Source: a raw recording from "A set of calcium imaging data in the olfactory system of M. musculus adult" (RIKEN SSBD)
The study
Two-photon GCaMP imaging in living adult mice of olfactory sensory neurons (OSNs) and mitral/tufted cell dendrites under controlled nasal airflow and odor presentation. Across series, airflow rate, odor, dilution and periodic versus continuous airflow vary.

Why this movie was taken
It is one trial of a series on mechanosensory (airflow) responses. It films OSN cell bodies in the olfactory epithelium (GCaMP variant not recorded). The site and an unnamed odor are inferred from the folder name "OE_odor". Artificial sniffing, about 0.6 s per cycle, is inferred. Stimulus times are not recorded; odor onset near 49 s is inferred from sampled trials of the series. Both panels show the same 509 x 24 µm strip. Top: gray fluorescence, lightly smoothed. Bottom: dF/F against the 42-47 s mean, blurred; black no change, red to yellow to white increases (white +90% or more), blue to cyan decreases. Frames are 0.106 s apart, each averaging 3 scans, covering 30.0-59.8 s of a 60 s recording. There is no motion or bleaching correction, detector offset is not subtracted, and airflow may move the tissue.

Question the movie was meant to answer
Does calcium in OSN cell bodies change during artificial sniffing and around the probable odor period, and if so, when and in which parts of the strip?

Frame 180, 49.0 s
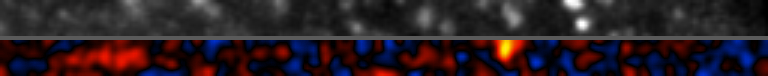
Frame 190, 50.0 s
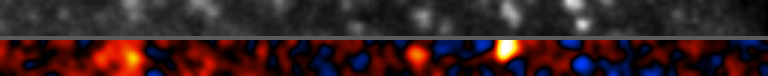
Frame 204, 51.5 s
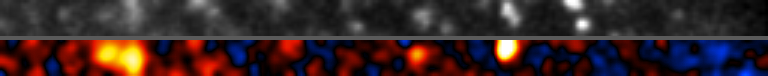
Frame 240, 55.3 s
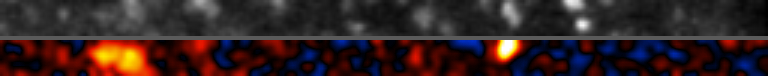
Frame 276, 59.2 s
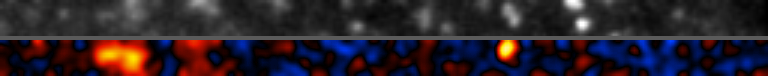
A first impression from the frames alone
A nearly invisible OSN-sized site gives by far the largest and longest response. Seen: from about 48.5 s a patch in dim tissue rises and passes the +90% display ceiling. It becomes a body about as bright as its neighbour, peaks near +150% at about 52.4 s (earlier measurement), and still holds about 45% of peak at 59.8 s. The brightest OSN and most of the strip stay flat. Inference: this is probably a separate OSN with low resting calcium and a receptor matched to the odor, or an airflow-sensitive OSN activated at delivery. Its dim baseline and the unsubtracted detector offset make the true fractional change uncertain.

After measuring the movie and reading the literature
A dim nose neuron lights up with odor
In one trial in a living mouse's nose, one spot the size of a smell-sensing cell, faint at rest, brightens strongly about when an odor was probably delivered while the cell touching it stays unchanged; the cause was not tested, but a quiet neuron responding to odor fits best.

The tests that would settle the cause could not be run: no repeat trial, clean-air switch, stimulus record, depth stack or reference channel was available, and no other movie could be opened. What follows rests on one site in one trial.

The site is real. Before 48 s a small area beside a moderately bright cell shows only a faint shoulder, and none of 165 frames rises above noise. From 48.2 s it grows into a round body the size of its neighbour, about 8 µm away, peaks at 52.3 s, and keeps 48% of its peak at the end. Its fitted brightness goes from 7 to 71 units while the neighbour stays near 45.

Movement of the neighbour does not explain it. Two fixed bodies reproduce the later image far better than any shifted copy of the earlier one, and shifts that brighten the site drain the neighbour, which does not happen. Scan averaging and display smoothing cannot create it: the noise is not positively correlated between frames and blurs over about 3 µm, less than the separation. One plane cannot fully exclude a cell moving in from another depth, though nearby cells hold their brightness.

Two phrases in the first reading need narrowing. The site has the largest change of 28 bright spots, 45.9 units against 12.8 for the next, but 3 of the 9 other spots with z above 5 keep a larger share at the end, so 'longest' is wrong; the left patch also sums to more signal. The strip is not mostly silent: 10 of 28 spots change with z above 5, mostly weakly, while the 7 at the right show no rise. The +150% depends on an unknown offset; I obtain +107% to +254%.

The cause is inferred. Sites begin within about half a second, but not together. The sniff rhythm keeps its frequency, so ongoing sniffing alone does not drive the rise. Its amplitude on one flat cell is slightly high at 48-54 s, so a pressure change at delivery is not excluded. Rhythmic flicker at the site appears with the response, at a strength seen in non-responding cells, so it is no evidence for sniff-locked calcium.

A dim resting cell is ordinary: PMC9354957 states that low spontaneous activity limits resting OSN fluorescence and shows varied odor responses. The source paper could not be read and may plot this trial. Verdict: a sound single-trial example of a known kind, with nothing new in kind.

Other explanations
1. Neighbour displaced sideways (<2%). For: touching, no motion correction. Against: a shift of (-5,-4) px gives 34.8 for the site and 23.8 for the neighbour; the data give 67.3 and 46.1.
2. Spill or brightening of the neighbour (<2%). Against: doubling neighbour contrast raises the site only from 7.3 to 14.5, and it does not brighten.
3. A bright cell moving in from another depth (about 5%). For: single plane; bright bodies flicker with the sniff while the gap between bodies flickers in antiphase, which suggests motion or focus. Against: cells 8-50 µm away keep their brightness through a smooth 4 s rise and slow decay.
4. Airflow or valve-pressure response (about 12%). For: no clean-air control; rhythm amplitude on C slightly high at 48-54 s. Against: 0 of 165 earlier frames raised under continuous sniffing; same rhythm frequency after onset.
5. Non-OSN cell, another compartment, or part of the neighbour (about 5%). For: no marker; the two bodies touch. Against: width equals neighbouring bodies; neighbour stays flat.

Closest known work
Nearest opened: PMC9354957, two-photon GCaMP3 imaging of OSN bodies in living mouse epithelium. It states that low spontaneous activity limits resting fluorescence, suggests odor pulses to optimize the imaging plane, and reports 410 odor-modulated OSNs with waveform and latency differing from cell to cell. Same: dim resting OSNs, varied odor responses. Differs: 2 s and 60 s pulses, freely breathing mice, hundreds of cells. Left as new here: nothing in kind, only one more single-trial example under inferred artificial sniffing.
PMC7335155 (passages opened): OSN bodies in vivo, 32 odors, the responding fraction varying with odor. Same: cell-specific odor responses. Differs: tuning and mixture focus; the passages read do not discuss dim resting cells.
PMC8260259 (tried): not in the open collection. Inagaki 2020, Cell Rep 31:107814: known from the reference list only, not opened.

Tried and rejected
Lateral motion: centroids, block registration, synthetic shifts; rejected. Neighbour brightening or blur: synthetic tests; rejected. Frozen frames: smallest frame-to-frame difference 5.3, none. Gray saturation 0.05% of pixels. Bleaching: bright bodies stable.
Averaging and excerpting: each frame averages 3 scans, and adjacent frames show no positive noise correlation (-0.06), so averaging cannot make a seconds-long rise. Display smoothing gives noise correlation 0.5 at about 5 px (3.3 µm), less than the 8.1 µm separation. The 42-47 s baseline affects only the dF/F panel; the rise is in the gray panel. Starting at 30 s hides earlier activity and ending at 60 s truncates the decay. A single plane cannot separate depths.
Sniff-locked calcium here: not shown. Modulation reaches 5-6% during the response, but bodies that do not respond show 4-8% at similar phase.
Also against a simple picture: one pre-48 s window somewhere in the strip reached +121% in a check (99th percentile +36%), probably because the display black level makes ratios unstable in dark tissue; so I rely on amplitudes. After onset, fast residuals of site and neighbour correlate at 0.22, consistent with shared motion or fit crosstalk.
Colour decoding crashed once, redone.

